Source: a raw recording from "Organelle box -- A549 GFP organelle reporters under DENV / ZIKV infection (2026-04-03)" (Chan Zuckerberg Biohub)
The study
Live A549 human lung adenocarcinoma cells, each well carrying one GFP-tagged organelle marker, were imaged in 3D every 6 hours on a spinning-disk confocal, in two uninfected replicate wells, one Dengue-virus well and one Zika-virus well per marker.

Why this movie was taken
It is one of nine fields from Dengue well C6 with this marker, in a collection for comparing organelles across conditions; it was not chosen for what it shows. Left: GFP-tagged MAP1LC3B (autophagosome marker), maximum projection that may not span the whole cell depth, gamma 0.7, brightest parts can saturate. Right: label-free phase, one plane, reconstructed from brightfield. Scale 0.352 µm per pixel; no scale bar. Four frames, at 0, 6, 12 and 18 h after the first frame; filming began a few hours after virus was added, exact delay and dose not given. No channel reports which cells are infected. Cells can move, divide or detach unseen between frames. Contrast is fixed across movies of this marker; bleaching, drift and focus are uncorrected. Fields of one well may overlap and are not independent replicates.

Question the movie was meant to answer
Do the amount and distribution of GFP-MAP1LC3B, and the cells' appearance in phase, change over 18 h in the Dengue-virus well, and how do they compare with uninfected and Zika wells?

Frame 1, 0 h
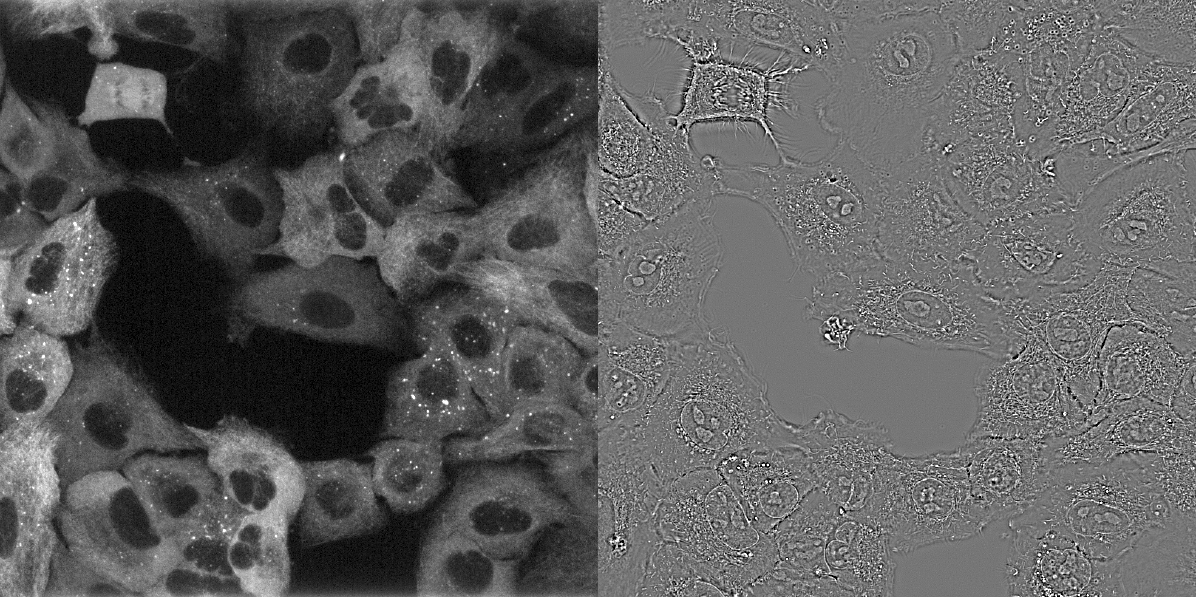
These A549 lung epithelial cells carry GFP-tagged LC3B, a reporter of autophagy. Normally LC3B is mostly soluble; when a cell builds an autophagosome, LC3B is joined to phosphatidylethanolamine on the growing membrane and concentrates into puncta, until lysosomal fusion degrades the inner pool. Puncta therefore count structures present at one moment, and can rise through faster formation or slower clearance. In other work, dengue virus, which replicates on remodelled ER, induces autophagy and draws on lipophagy, and may later impair flux; the experiment asks whether LC3B and cell form shift as infection proceeds.

Here, a few hours after virus addition, LC3B is mainly diffuse in the cytoplasm and low in nuclei. Its faint fibrous texture in some cells may reflect microtubule association. A minority of cells hold many bright puncta, neighbours almost none, so autophagosome load already differs between cells; this could be basal autophagy, reporter aggregates or early infection, and nothing marks infected cells. Most cells are spread, with clear nucleoli in phase, and border open gaps. Several nuclei are lobed or multiple. One compact, LC3B-bright cell, tethered by retraction fibres, is probably in anaphase, as two parallel bands exclude GFP. Widespread cell damage is not evident.

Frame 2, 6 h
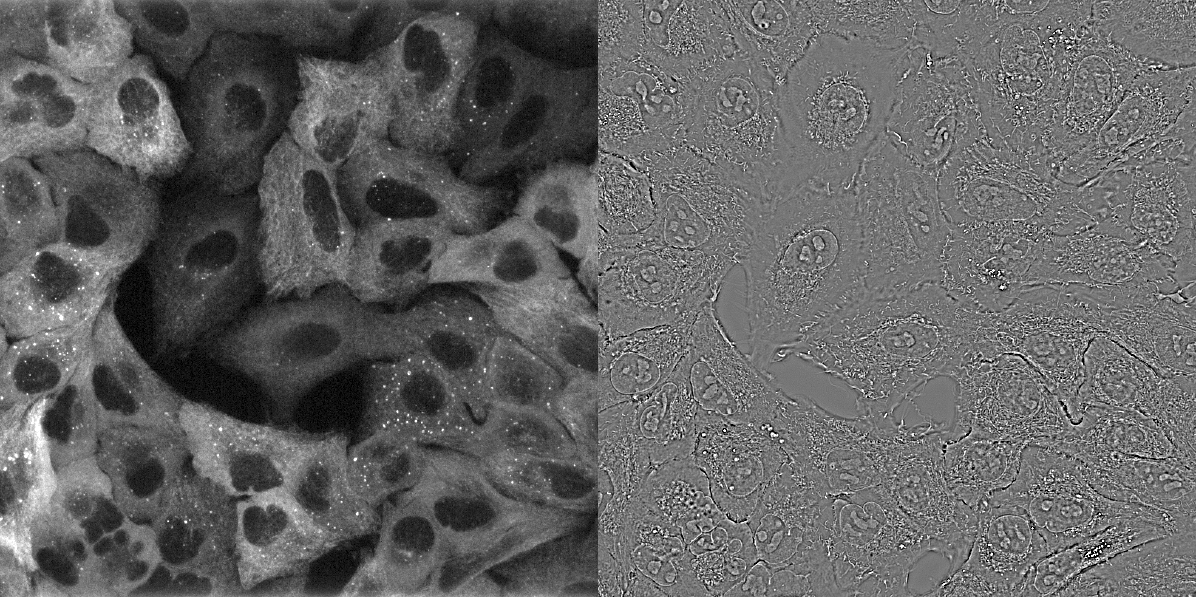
The cells are still motile and growing rather than succumbing to infection: from several sides, bordering cells have spread thin lamellae and moved into the cell-free space, so the large central gap is now a few small pockets. This is ordinary epithelial gap filling, probably driven by actin protrusion at free edges, helped by division. The anaphase cell is no longer compact, and spread, LC3B-bright cells occupy its area; some are probably its daughters, though a 6 h step cannot prove lineage.

Autophagosome load stays uneven. Cells at the left border and right of the gap still carry many LC3B puncta, while most neighbours have few, with no clear field-wide rise. Persistent numbers do not mean the same vesicles persist, since formation and clearance can balance. A dim cell entering the gap has puncta clustered beside its nucleus, perhaps through dynein transport toward lysosomes. Lobed nuclei remain, as before. Phase shows no widespread rounding or blebbing, so a dengue-specific response is not yet evident.

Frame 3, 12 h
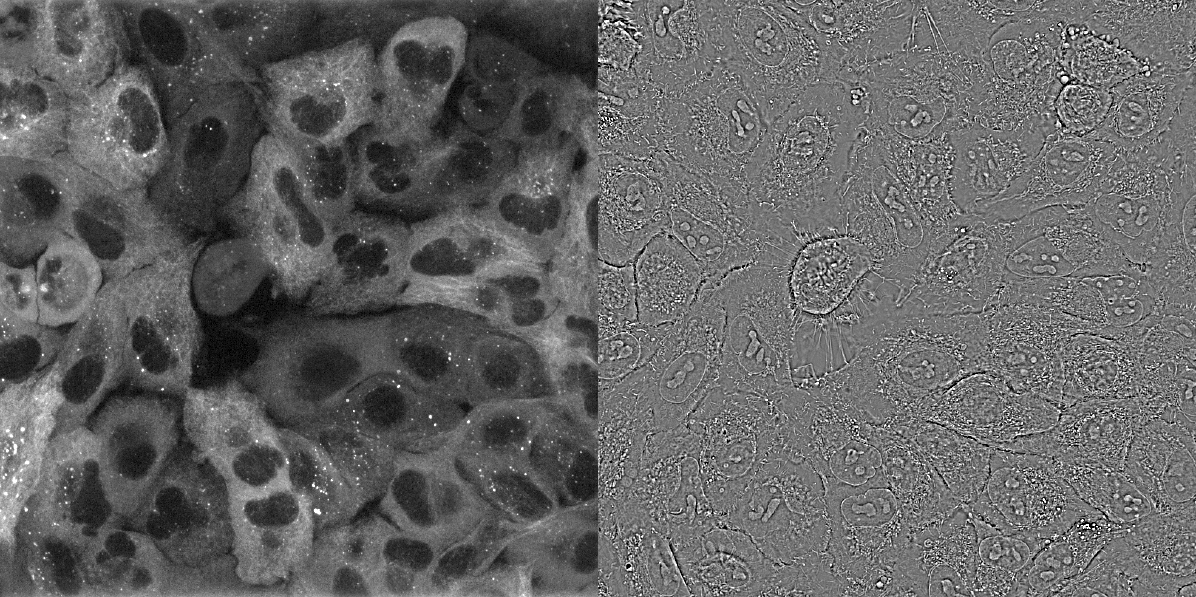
The monolayer is still dividing and closing, so infection has not halted the cell cycle here. At the gap, a dim cell has rounded up, GFP fills its body without a nuclear void except for a faint slanting band, and phase shows retraction fibres around it. It is probably in metaphase, and may be the dim cell that had perinuclear puncta at 6 h. At the left border, two rounded cells share a thin straight boundary with paired LC3B-bright foci, each about 2 µm wide, facing across it, suggesting late cytokinesis; the foci may be LC3B on midbody or centrosomal microtubules, or clustered vesicles. A pair in an uninfected well carries the same foci, so they need no virus. At upper right, two compact, blebbing neighbours of equal GFP level, one with irregular GFP-free patches instead of a nucleus, are probably also finishing division, though early death is possible.

Autophagosome load remains patchy. The bright left-border cell keeps large puncta, while cells right of the gap show fewer than at 6 h, perhaps through clearance, dilution or cell movement. The rounded cells have few dispersed puncta, as reported in mitosis, where new autophagosomes are repressed (PMC7138195), although others find flux still active (PMC5129964). Lobed nuclei look more common, possibly from faulty segregation.

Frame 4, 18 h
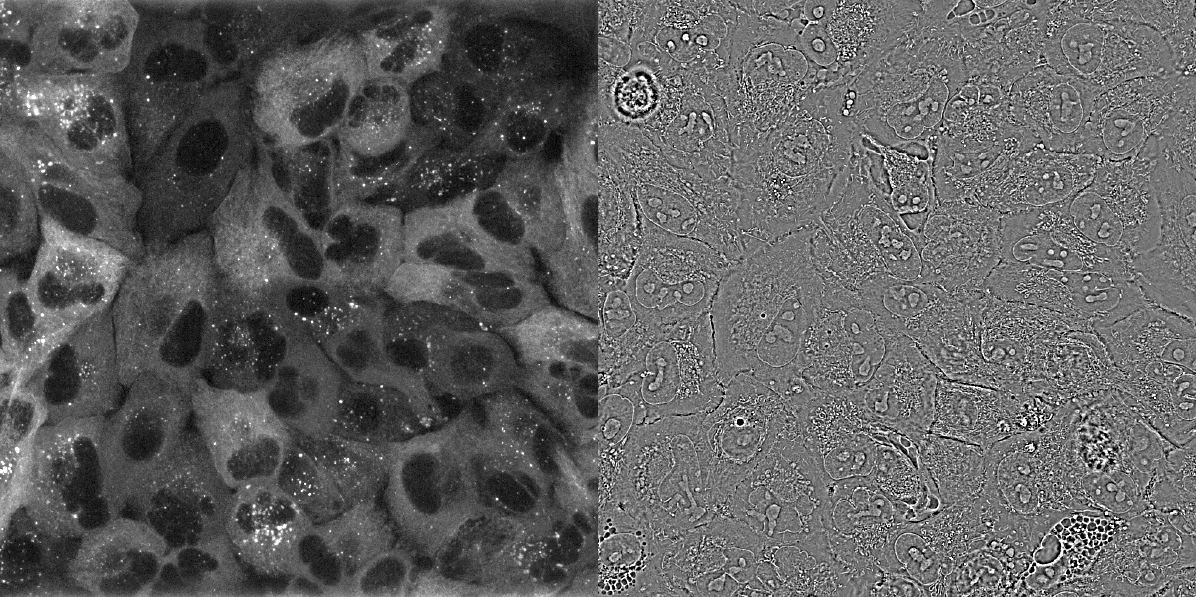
Autophagosome load has risen across much of the monolayer: bright LC3B puncta increased about 1.7-fold since 12 h, many cells that were nearly plain now hold them, and a few carry dense clusters. The diffuse signal fell by roughly a sixth, so part of the soluble pool may have moved onto membranes, though bleaching or focus could contribute. Formation may have accelerated or lysosomal clearance slowed. Uninfected fields reach a similar puncta density by 18 h, so crowding or nutrient depletion could suffice without dengue.

Many puncta gather beside the nucleus, some in the hollow of lobed or curved nuclei, probably near the centrosome where dynein delivers vesicles. In other work, flaviviruses also gather ER into compartments beside the nucleus (PMC10754076), but lobing was present from the start, so it is weak evidence here.

Spread cells have sealed the gap and occupy the 12 h mitotic sites, including the upper-right one, where dim cells now have clear nuclei; this fits completed or abandoned divisions. At the left border the paired LC3B foci are gone and dispersed puncta are present.

Phase now shows two cells at the lower borders packed with vacuoles, mostly 1–3 µm wide, two angular cells pulling away from neighbours, and a rounded body over LC3B-bright clusters near the upper left, perhaps dying. Local stress is emerging, but most cells remain spread.

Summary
LC3B is mostly soluble until it is lipidated onto growing autophagosomes. It then concentrates into puncta, which are lost when lysosomes fuse with them and degrade their contents, so puncta number reflects the balance of formation and clearance. At 0 h, GFP-LC3B was mainly diffuse and excluded from nuclei, and only a minority of cells held many puncta. By 6 h, bordering cells had spread lamellae and closed most of the central gap, while puncta stayed patchy. At 12 h, a rounded, probably mitotic cell sat at the gap, a rounded pair at the left border looked like late cytokinesis, and a compact pair at upper right was probably also dividing; puncta had thinned in cells right of the former gap. By 18 h the gap was sealed, bright puncta had risen about 1.7-fold, many previously plain cells held them, often beside the nucleus, and a few carried dense clusters. Two cells had become heavily vacuolated and one rounded body may be a dying cell. Most cells remained spread, so autophagosome load rose without widespread cell loss in this field.

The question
Partly. Within this field, bright LC3B puncta went from about 71 per 10,000 µm² of cell area at 0 h to 92, 81 and 139 at 6, 12 and 18 h, and became more widely shared between cells; the main rise came between 12 and 18 h. In phase, the monolayer filled in, and densely packed vacuoles appeared only at 18 h, in a few cells, though single cells held smaller vesicle clusters at 0 and 6 h. Three uninfected fields from two wells ended at 114–145, from 84–134 at 0 h; a second dengue field rose from 96 to 123, and one Zika field went from 94 to 100. This field's final puncta load therefore lies within the uninfected range, and no dengue-specific increase is shown. Diffuse GFP fell in both dengue fields and the Zika field but was steady or slightly higher in the uninfected ones, a possible difference that so few fields cannot establish. Uninfected fields also have lobed nuclei, mitotic cells and an occasional vacuolated cell. Infected cells are unmarked, crowding advanced at the same time, focus may have varied, and puncta alone cannot separate faster formation from blocked clearance. In other work on A549 cells, dengue mainly blocked autophagic degradation at 36–48 h after infection (PMC8540618), probably later than this movie reaches.

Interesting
1. Two cells at the lower borders are packed with phase-visible vacuoles, mostly 1–3 µm wide, at 18 h, without matching LC3B rings that I can make out. They are dark where nucleoli are bright, so they are probably fluid-filled, such as swollen endosomes, lysosomes or ER, rather than lipid droplets or autophagosomes. Confidence is high in the vacuolation, low in its identity. One uninfected border cell holds a few similar dark vacuoles, so infection is not required. Test with LAMP1, ER and neutral-lipid labels plus viral envelope or NS3 staining.

2. Many nuclei are lobed or multiple from 0 h, and by 18 h some puncta lie in their hollows. Lobing is comparably common in uninfected fields and also tends to rise there, so it probably belongs to this cell line, through failed divisions or crowding, and centrosomal vesicle gathering may explain the puncta. Confidence is moderate. Stain pericentrin, lamin and double-stranded RNA in matched wells.

3. At 12 h, two rounded cells at the left border held paired LC3B-bright foci about 2 µm wide, gone by 18 h. An uninfected pair shows the same foci facing across its shared boundary, so this is probably a feature of late division, not infection. LC3B may bind division microtubules, or vesicles may cluster there. Confidence is high in the pattern, low in its make-up. Image every few minutes with tubulin, and compare with a lipidation-deficient G120A LC3B.

